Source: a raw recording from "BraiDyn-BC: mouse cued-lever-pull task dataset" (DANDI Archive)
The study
25 water-restricted, head-fixed mice were trained over 15 sessions to pull a lever with the right forelimb within 1 s of a tone and hold it for a water drop, during wide-field imaging of the dorsal cortex. The collection links cortex-wide activity to movement and learning.

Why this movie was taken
It is one unselected excerpt, possibly uneventful, from training day 6 (48 of 108 trials rewarded) of awake female VG1-GC#109 (VGluT1-Cre::Ai162, 124 days). GCaMP6s in excitatory neurons reports population calcium, not single cells, through intact skull. Olfactory bulbs top, visual cortex bottom, left hemisphere left. Left panel: blue-excited fluorescence, fixed contrast. Right: blue minus violet dF/F against each pixel's 25th percentile in the clip, -8.5% (black) to +25.9% (white); some blood-flow signal may remain on vessels. Clip 0-59.4 s, 199 frames, nine raw frames averaged each (about 0.3 s), so faster events blur. No spatial scale. A 0.2 s tone at 3.8 s was missed (no water). Lever bouts: 5.3-5.9, 8.5, 9.9-10.5, 14.2-16.4, 17.4, 20.6-22.7, 25.9-27.2, 29.1, 31.4-32.7, 34.7-35.7, 38.7-38.9, 40.0-40.5, 42.7, 46.1-47.3, 51.0-53.4, 56.8 s; licks accompany many, and also occur at 2.9-4.1 and 58.7-59.2 s.

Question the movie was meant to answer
Does activity across dorsal cortex change around the tone, lever pulls, licking or body movement, and if so where and when?

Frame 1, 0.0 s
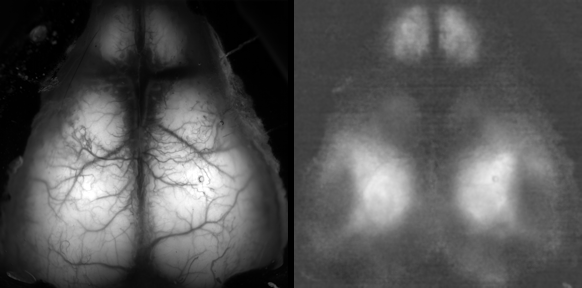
The excitatory neurons of this mouse's dorsal cortex, seen through intact skull, form linked maps across both hemispheres: frontal motor areas, somatosensory body maps behind and lateral to them, retrosplenial cortex along the midline and visual cortex at the back, with the olfactory bulbs in front. When these neurons fire, calcium enters and GCaMP6s brightens. The signal pools many cells and their processes and outlasts spiking by up to a second or so. Motor areas normally help drive a right forelimb pull, chiefly from the left hemisphere, while touch and proprioception return to somatosensory cortex; callosal connections and shared arousal often engage both sides. The excerpt tests how these areas change around a missed tone, many pulls and licking.

The cortex is already active, before any listed pull or lick. Calcium is about 20% above baseline in two nearly mirror-image parietal territories, probably limb and trunk somatosensory cortex, with arms reaching anterolaterally, perhaps toward forelimb or face areas. The adjacent lateral cortex, perhaps whisker or neighbouring snout cortex, stays low, as do most of frontal and visual cortex. Both olfactory bulbs are also raised, possibly with sniffing. The symmetry would suit a bilateral body movement or postural shift, but the load sensor averages only 0.4 of its session mean over the first 2 s, so any such movement was probably ending or had ended before the clip. Residual blood-flow signal could contribute, and one frame cannot show when this activity began.

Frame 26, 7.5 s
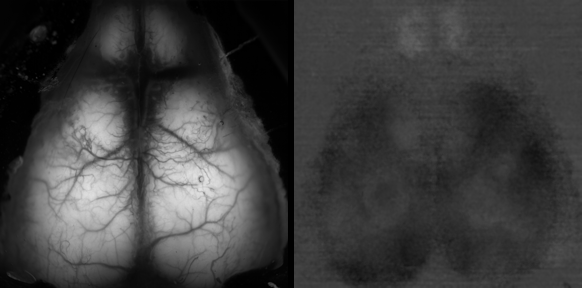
The cortex passes through brief, nearly symmetric active states and then falls quiet. The opening parietal activity is gone by 1.2 s, so it was a passing bout. By 2.4 s, before licking starts at 2.9 s, excitatory neurons in medial frontal cortex, probably secondary motor, raise calcium to about 9% on both sides while the olfactory bulbs dip. This could be preparation to lick, but it is one occurrence.

As licking begins, at 2.7-3.0 s, calcium climbs across nearly all dorsal cortex, most in lateral and parietal areas; by 3.6 s it is concentrating in parietal, anterolateral and lateral frontal cortex while the medial frontal signal declines. The tone, at 3.8 s, cannot have started this. Bright midline vessels show that residual blood-flow signal contaminates that moment. The lateral and parietal areas are still raised at 5.1 s, just before the 5.3 s pull, and at 6.3 s, just after it, while medial frontal cortex is low. Neither hemisphere clearly leads, which fits bilateral movement or arousal better than a forelimb command alone. By 7.5 s most of cortex is low, so this state ended within about 1.6 s of release.

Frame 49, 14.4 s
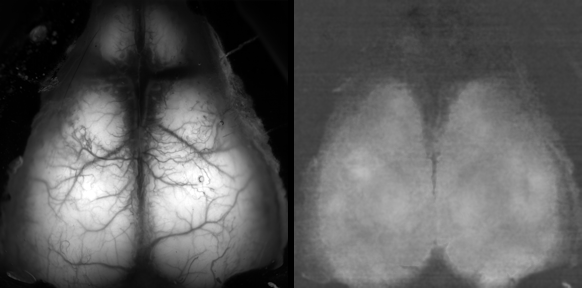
The cortex alternates between parietal-lateral activity, medial frontal activity and a brief global low, so no single map marks a pull. Just after the 8.5 s pull, calcium is raised across frontal, parietal and lateral cortex but less in visual cortex; bright vessels suggest some blood flow or motion. At the 9.9 s pull, parietal and anterolateral somatosensory areas are strong on both sides and both bulbs rise, while medial frontal cortex dips. The limb-to-face arcs outlast the 10.5 s release, then all cortex is low by 12.0 s.

At 13.2 s, a second before the next pull, medial frontal neurons are active on both sides while parietal cortex and bulbs are low, much as at 2.4 s. That recurrence fits preparation, but also an internal state unrelated to pulling. At 14.4 s, just after pull onset, nearly all dorsal cortex is active, including visual cortex, probably from arousal. A small left focus, probably forelimb cortex, lacks an equal right partner: the first hint of a right-limb signal.

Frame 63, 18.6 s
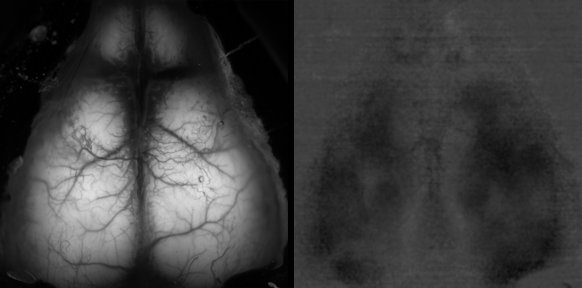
The cortex turns a brain-wide activation into a sustained, bilateral body-map state during the long pull, then shuts it down. Within about 0.6 s of the global activation at 14.4 s, excitatory calcium concentrates in parietal, probably limb and trunk, cortex while medial frontal cortex falls. Both olfactory bulbs climb to strong activity by 15.9 s, perhaps through sniffing. The anterolateral, probably face and forelimb, arcs strengthen later and remain strong at 17.1 s, after the 16.4 s release and before the brief 17.4 s pull. The last lick contact is at 16.6 s, so licking at the spout does not explain this later strengthening; other facial or limb movement, with some GCaMP6s lag, is likelier than lever holding alone.

The left focus does not persist; at 15.9-16.5 s a right anterior parietal spot is brighter instead, weakening the right-limb reading. Midline vessels brighten during the pull and fade by 17.1 s, probably residual blood flow. At 18.0 s visual cortex, mainly left, is briefly raised as the body maps fade, and by 18.6 s most cortex is low, with the medial frontal and retrosplenial midline least affected, repeating the earlier post-bout quiet.

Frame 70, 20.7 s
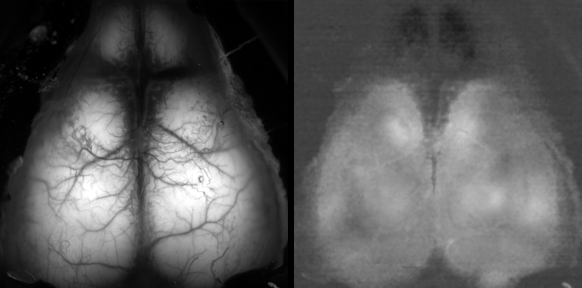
The cortex rebuilds activity from medial frontal cortex outward, then switches to brain-wide activation as the 20.6 s pull begins. The post-bout quiet first deepens, with somatosensory and lateral frontal areas lowest at 18.9-19.2 s while the midline strip and visual cortex are spared. By 19.8 s, about 0.8 s before the pull, excitatory neurons in medial frontal cortex, probably secondary motor, raise calcium on both sides as the olfactory bulbs dip. Retrosplenial and visual areas join by 20.1 s, and the medial frontal signal is strong by 20.4 s.

By 20.7 s nearly all dorsal cortex is raised. This medial-frontal-then-global order repeats that before the 14.4 s activation, strengthening a link to preparation, although rising arousal could cause both the brain state and the pull. The added parietal and lateral foci, perhaps trunk and whisker cortex, are stronger on the right, so they do not support a right-forelimb signal. The bulbs stay low, so the surge is not uniform brightening.

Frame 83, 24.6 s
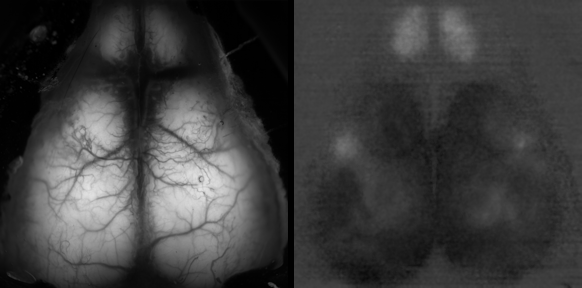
The cortex repeats the long-pull sequence of 14.4-18.6 s, passing from brain-wide activation to body-map activity and then quiet. By 21.3 s excitatory calcium concentrates in bilateral parietal, probably limb and trunk, cortex as medial frontal cortex falls; visual cortex is also raised, to about 15%, and fades during the hold. The anterolateral, probably face and forelimb, arcs are strong by 22.8 s and still raised at 23.4 s, after the 22.6 s release and shortly after the last lick contact at 23.0 s. The load sensor averages 1.7 times its session mean over 22-24 s, so this late activity accompanies real body movement beyond the hold, although arousal could still drive part of it.

The left parietal patch reaches further forward and sideways at 21.3-21.9 s, but a right anterior parietal spot dominates by 22.8 s, so no lasting right-limb signal appears. Midline vessels brighten at 21.9-22.8 s, probably residual blood flow.

Cortex dims quickly from 23.4 s to 24.6 s, leaving two small lateral foci, possibly mouth cortex, the left stronger. The olfactory bulbs peak late, near 23% at 22.8 s, and outlast most of the cortical activity, so their drive, perhaps sniffing, is partly separate.

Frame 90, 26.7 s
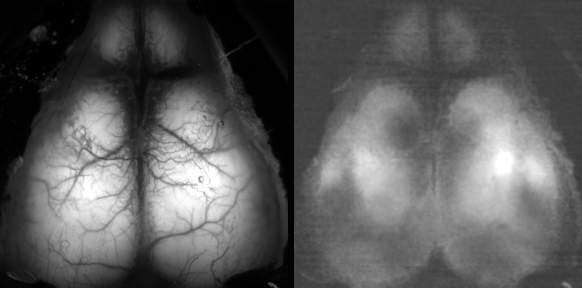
The cortex leaves a deep quiet, comparable with the low at 12.0 s, and is recruited within about a second around the 25.9 s pull. Excitatory calcium is lowest at 25.2 s, especially in right somatosensory cortex, with the midline only slightly less affected. By 25.8 s frontal motor areas and lateral patches, perhaps whisker or face cortex, are raised on both sides while the bulbs are near their low point. Because 0.3 s averaging may include pull onset, this activity cannot be called preparatory; medial frontal cortex is still at or below baseline through 25.5 s.

Nearly all cortex is raised at 26.1 s. By 26.4-26.7 s, mid-hold, activity concentrates in parietal and lateral body maps, posterior medial frontal cortex falls, and the bulbs recover: the third run of this sequence.

The strongest focus, in right anterior parietal cortex, probably limb, grows from a spot still low at 25.8 s to about 25% by 26.7 s. Its return in all three long pulls suggests a consistent left-body component, perhaps left forelimb bracing, although limb movement is not shown; the left counterpart is weaker.

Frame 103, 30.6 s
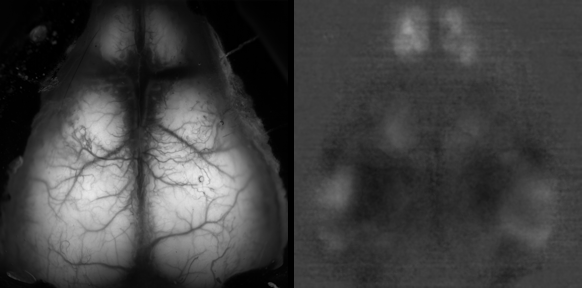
The cortex carries the body-map state past the 27.2 s release, then shuts it down from the limb and trunk areas outward. Excitatory calcium is still very strong at 27.9 s in parietal and anterolateral cortex. The right-sided dominance has spread along the hemisphere rather than only decaying, which GCaMP6s lag alone would not explain. Continuing movement is likelier, weakening my suggestion of left-forelimb bracing during the hold.

By 28.8 s activity has shrunk to rings around the low, perhaps whisker or snout, fields. The rings' posterolateral rim strengthens on both sides by 29.4 s, to about 15%, spreads further on the right, and stands out at 30.0 s as surrounding cortex dims. It may be posterior whisker, auditory or higher visual cortex. It was raised before the 29.1 s pull, which brings no brain-wide surge here, so a brief pull need not recruit the whole cortex.

The bulbs climb again after the maps have shrunk, to about 22% on the left and 17% on the right at 29.7-30.0 s, then fall; bulb activity can therefore rise without a matching body-map rise. At 30.6 s the parietal maps are back below baseline, about 4% down, with lateral foci remaining and medial frontal cortex only at baseline.

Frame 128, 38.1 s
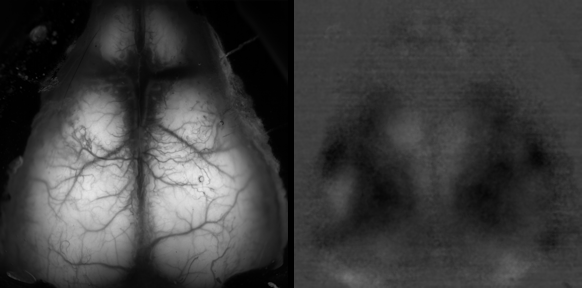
The cortex runs the body-map sequence twice more, but the quiet between runs takes a different form. During the 31.4-32.7 s pull, calcium is broadly raised by 31.8 s, with medial frontal cortex already lower. At 33.0 s, after release, it concentrates in parietal and anterolateral body maps while both olfactory bulbs peak. Left visual cortex rises alongside the maps from 32.4 s, to about 10%, and stays up as they fade; right visual cortex joins only at 33.9 s.

By 34.2 s frontal motor and lateral cortex are profoundly low, yet visual cortex is still active on both sides, so it outlasts the maps rather than replacing them. Visual calcium falls back by 34.5 s. Medial frontal cortex is also below baseline at 34.2 s and still low as the 34.7 s pull begins, so a medial frontal build-up does not precede every pull. The brain holds still in the image, so movement of the tissue does not explain the regional pattern.

At 35.7 s the right anterior parietal focus dominates again. It surrounds a fixed optical mark, so local optics may add to the asymmetry. The maps fade by 36.9 s, before the bulbs. By 38.1 s medial frontal cortex is only slightly above baseline, left more, 0.6 s before the next pull, while body maps and bulbs are low.

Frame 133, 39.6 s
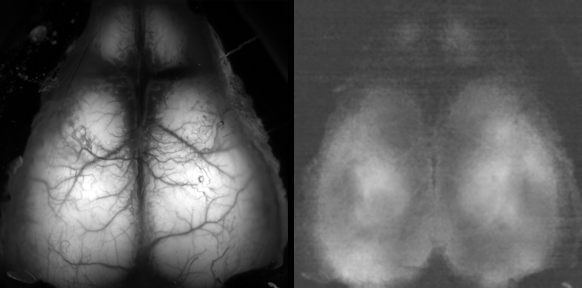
The cortex goes from deep quiet to body-map activity in about 1.2 s around a pull lasting only 0.2 s, so a long hold is not needed for this sequence. At 38.4 s frontal-lateral and somatosensory calcium falls further, with medial frontal cortex relatively spared. As the 38.7 s pull begins, excitatory neurons rise in left medial frontal cortex and in lateral patches, probably whisker cortex, on both sides but left first. The left frontal focus, already present at 38.1 s, could carry a right-forelimb command, but this asymmetry has not been consistent across pulls.

By 39.0 s nearly all cortex is raised and the right lateral patch has caught up. Bright vessels at 38.7-39.3 s suggest some blood flow or motion. After release, activity shifts to parietal and anterolateral maps by 39.6 s, while medial frontal cortex and the whisker fields fall relative to them. The bulbs again rise late, and left posterior visual cortex brightens too. Whisking or facial movement may therefore precede the limb and trunk component, though neither is shown.

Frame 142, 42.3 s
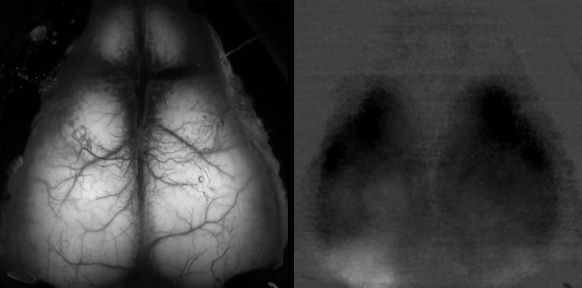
The cortex absorbs the 40.0-40.5 s pull into a body-map state already under way, while visual cortex climbs with the maps and then outlasts them. Excitatory calcium sharpens by 40.2 s into two parietal, probably limb and trunk, patches and anterolateral arcs, with medial frontal cortex and the lateral, perhaps whisker, fields low. No new brain-wide surge appears, so that surge may mark leaving quiet rather than pulling itself. The parietal patches are nearly balanced, so the right-sided dominance is not fixed.

The bulbs peak at 40.5 s and are weak by 41.4 s while the body maps persist, so they do not always outlast cortex. Visual cortex, already raised at 39.6 s, is strongest on both sides at 41.1 s, at about 24%, when the parietal maps are still near full strength. It then declines with them: the left part is only about 8% and the right about 2% at 42.3 s, when frontal and lateral areas are profoundly low. This resembles the lingering visual signal at 34.2 s and fits visual, eye-related or arousal drive that begins during movement and fades late, though delayed blood-flow effects could deepen the frontal low. Medial frontal cortex is only relatively spared at 42.0 s and shows no build-up 0.4 s before the next pull.

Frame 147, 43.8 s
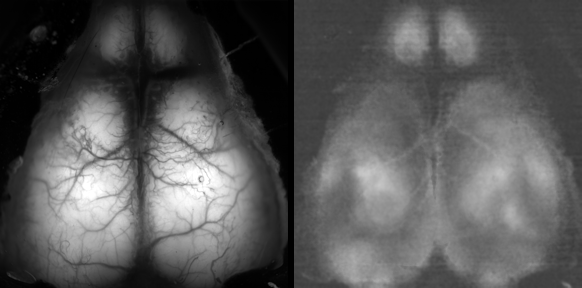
The cortex leaves its deep frontal-lateral low around the brief 42.7 s pull and rebuilds the body-map state without the strong brain-wide surge seen at earlier exits from quiet. At 42.6 s, an average that spans the pull, somatosensory cortex is still low and only the medial frontal strip is spared, so no broad rise leads this pull. By 42.9 s, as licking starts, calcium has risen modestly almost everywhere. A small left frontal focus, without an equal compact partner on the right, fades by 43.5 s. It loosely recalls the left frontal signal at 38.7 s and could be right-forelimb motor drive, but here it follows the pull's onset.

Parietal and anterolateral maps then strengthen through 43.8 s, about a second after the pull. Licking is recorded throughout 42.8-43.8 s, so ongoing oral movement probably adds to GCaMP6s lag. This time the left anterior parietal focus, probably limb cortex, is slightly the brighter, as right-limb feedback would predict, although the right hemisphere is also active. Left visual cortex rises with the maps, to about 13%. The bulbs again follow, appearing at 43.2 s and strong by 43.8 s. Vessels brighten from 42.9 s, so residual blood flow may contribute to the early rise.

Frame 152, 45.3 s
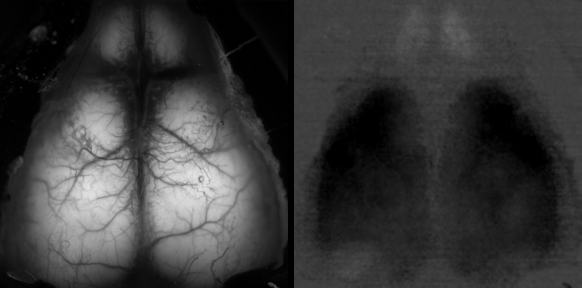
The cortex completes the body-map state and then drops into a deep bilateral quiet well before the 46.1 s pull. At 44.1 s excitatory calcium peaks in the parietal and anterolateral maps, left slightly stronger, while medial frontal cortex falls and the lateral, perhaps whisker, fields stay lower. The maps still hold their shape at 44.4 s, but only faint parietal remnants survive by 44.7 s. The bulbs outlast them, fading by 45.3 s.

By 45.3 s lateral frontal and anterolateral cortex are profoundly low on both sides. So broad and rapid a fall suggests excitatory firing drops together across areas, probably as movement or arousal ends, with GCaMP6s decay setting part of its speed; the baseline is a low percentile of this clip, so falling below it does not itself mean silence. The deepest low lies ahead of the strongest parietal activity, so a simple local blood-flow aftereffect fits poorly, though some contribution is possible. Medial frontal cortex is only relatively spared, with no build-up yet. Left visual cortex was strongly active alongside the maps at 44.1 s, lingers weakly as they fade, and is near baseline by 45.3 s.

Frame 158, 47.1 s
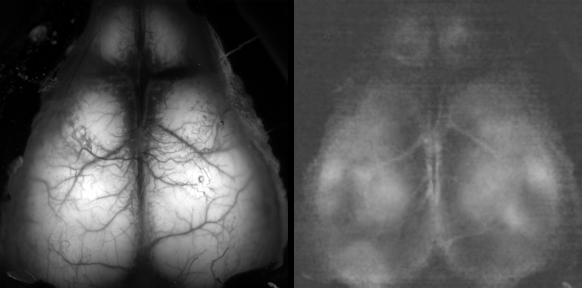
The cortex leaves a deep low and is recruited in stages: medial frontal, lateral and visual cortex first, limb and trunk maps later. Through 45.6-45.9 s, frontal-lateral and somatosensory calcium is profoundly low while medial frontal cortex is spared, with no clear rise above baseline before the 46.1 s pull. Visual cortex brightens slightly on both sides at 45.6 s, left more, by only a few per cent. Here it does rebound within the low, whereas at 34.2 and 42.3 s it was still lingering from the preceding active state.

At 46.2 s, just after pull onset, calcium jumps in medial frontal cortex and lateral, perhaps whisker, patches, while parietal cortex lags and the bulbs are low. A left frontal focus is again stronger, as at 38.7 and 42.9 s, modestly favouring right-forelimb motor drive. Nearly all cortex is raised by 46.5 s. Parietal maps then sharpen by 47.1 s, still during the hold, as medial frontal cortex falls and the bulbs recover, consistent with later sensory feedback. Bright vessels from 46.2 s mean residual blood flow may inflate the jump.

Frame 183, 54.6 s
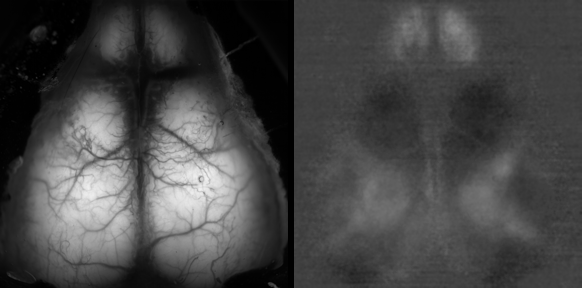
The cortex runs the full cycle again, and the 51.0-53.4 s pull gives the clearest left-sided bias of any long hold. The previous body-map state is still strong at 48.3 s, a second after release. As the parietal maps fade, activity moves briefly outward: visual cortex is raised at 48.6 s, then lateral frontal cortex on both sides and a right lateral patch at 48.9 s. By 49.5 s somatosensory and lateral frontal cortex have fallen below baseline, with medial frontal cortex less affected and the bulbs dim.

From 49.8 s, about 1.2 s before the next pull, excitatory neurons in medial frontal cortex raise calcium again on both sides. A weak, broader frontal rise at 50.1 s does not develop, and the bulbs reach a low. This lead recalls 13.2 and 19.8 s and suits preparation, or a failed start, but equally an internal state. At 51.0 s, around pull onset, medial frontal calcium doubles, with a compact left focus and a left lateral, perhaps whisker, patch. By 52.2 s activity has moved to parietal cortex and the bulbs have recovered. The left patch reaches anterolaterally, probably into forelimb cortex, and stays broader than the right at 53.4 s, as right-limb feedback predicts. Body load over 52-54 s is the highest of the clip so far, 2.1 times its session mean.

By 54.6 s frontal cortex is low while weak parietal activity and the bulbs persist. Visual cortex is also partly low, so this shutdown lacks the visual signal so far.

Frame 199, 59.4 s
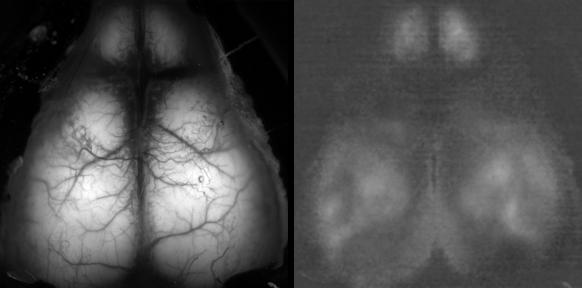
The cortex completes one more cycle around a brief pull, then re-enters a body-map state with licking but no listed pull. Excitatory calcium falls first in frontal and anterolateral cortex, by 54.9-55.2 s, then across parietal cortex by 56.1 s, as the bulbs drop slightly below baseline. Medial frontal cortex joins the low at 55.2 s and recovers early. Visual cortex falls as far as frontal cortex at 55.2 s, so visual activity does not always outlast the maps.

At 56.7 s, an average spanning the 56.8 s pull, frontal motor areas and lateral, perhaps whisker, patches are already raised to about 10% while parietal cortex lags; nearly all cortex is raised at 57.0 s. Bright vessels mean residual blood flow may inflate this. It fits a surge on leaving deep quiet, even with a brief pull. Parietal-anterolateral maps are strongest at 57.3-57.6 s as medial frontal cortex falls, and are already fading at 57.9 s when the bulbs peak.

Cortex is moderately low again at 58.5 s, with only slight medial frontal sparing. Bilateral parietal and lateral maps rise from 58.8 s, with licking, without a strong frontal or brain-wide surge, and are active with the bulbs at 59.4 s. This state is therefore not specific to pulling; oral, facial or postural movement, with arousal, probably contributes.

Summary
Excitatory neurons across this mouse's dorsal cortex worked as linked, largely bilateral maps that cycled between activity and quiet every few seconds. Parietal, probably limb and trunk, cortex was already active at 0.0 s, before any listed pull. In some cycles medial frontal cortex, probably secondary motor, became active while the body maps were low (13.2, 19.8, 49.8 s). Nearly all cortex then rose around pull onset (14.4, 20.7, 26.1, 46.5 s). Within about a second, calcium concentrated in parietal and anterolateral body maps while medial frontal cortex fell (15.9, 21.3, 39.6, 43.8 s). Across the clip, medial frontal activity ran about 0.6 s ahead of parietal activity and the olfactory bulbs about 0.6 s behind it. Parietal calcium followed the load-sensor record of body movement closely, so the maps probably reflect movement and its sensory feedback, prolonged by GCaMP6s decay. They often outlasted release, then collapsed below the clip baseline (18.9, 25.2, 45.3, 49.5 s). Brief pulls could also run the cycle (38.7, 56.8 s), whereas the 40.0 s pull joined a body-map state already under way.

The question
Yes for body movement, partly for the rest. In 2 s bins, parietal calcium correlated with body load at r = 0.87, against at most 0.54 when the load record was shifted in time; the relation recurred in this mouse at rest (0.69) and on training day 13 (0.92). Correlation does not separate movement from arousal. Activity changed around most pulls: broad recruitment near onset, then parietal-anterolateral maps, then quiet (20.7-25.2, 38.4-42.3, 46.2-49.5 s). Medial frontal activity clearly led only three of the ten pulls that began from quiet (14.2, 20.6, 51.0 s), and in the resting session similar rises occurred without pulls or much body movement, so preparation is not established. Elsewhere, motor cortex was inhibited from about 5 s before self-initiated lever pulls (PMC9671502). Right-forelimb specificity is weak: left foci appear at 38.7, 46.2 and 51.0-53.4 s, but right foci dominate at 26.7 and 35.7 s. Licking accompanies active maps at 3.0-3.6 and 58.8-59.4 s without a pull, but cannot be separated from other movement. The single missed tone at 3.8 s fell within activity that began by 2.7-3.0 s, so no tone response can be separated. Averaging blurs order. In-plane brain motion was negligible, but residual blood flow may inflate onsets.

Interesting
First, visual cortex often rises during the body-map state (21.3, 32.7, 39.6-41.1 s) and sometimes outlasts it while frontal and body-map cortex is low (34.2, 42.3 s); only at 45.6 s does it rebound slightly within a low, and at 55.2 s it falls with the rest. Visual cortex also rose with the main movement bouts of this mouse's resting session. In voltage imaging, arousal depolarises primary visual cortex before hyperpolarising it, but only hyperpolarises whisker cortex (PMC5883328), so arousal might explain both the visual rise and the quiet lateral fields here. Eye movement or changed visual input remain possible; eye and pupil video, with trials in darkness, would test this.

Second, the olfactory bulbs are low before or at several recruitments (20.4, 25.5, 50.7 s) and rise after the body maps (43.8, 57.9 s), although they peaked again at 30.0 s as the maps faded. Bulb neurons lock to the sniff rhythm, which changes with behavioural state (PMC7378796), so breathing may be coordinated with action, though haemodynamics could contribute. Confidence is moderate; record respiration and block airflow through the nostrils.

Third, brain-wide surges mainly accompany exits from quiet, and a pull during an active state adds none (40.0 s). The surge may therefore signal arousal or movement initiation rather than each pull. Confidence is low: surges were weaker at 31.5, 34.8 and 42.9 s and nearly absent at 58.8 s. Sort many pulls by preceding cortical state, pupil and body motion, using unaveraged frames.

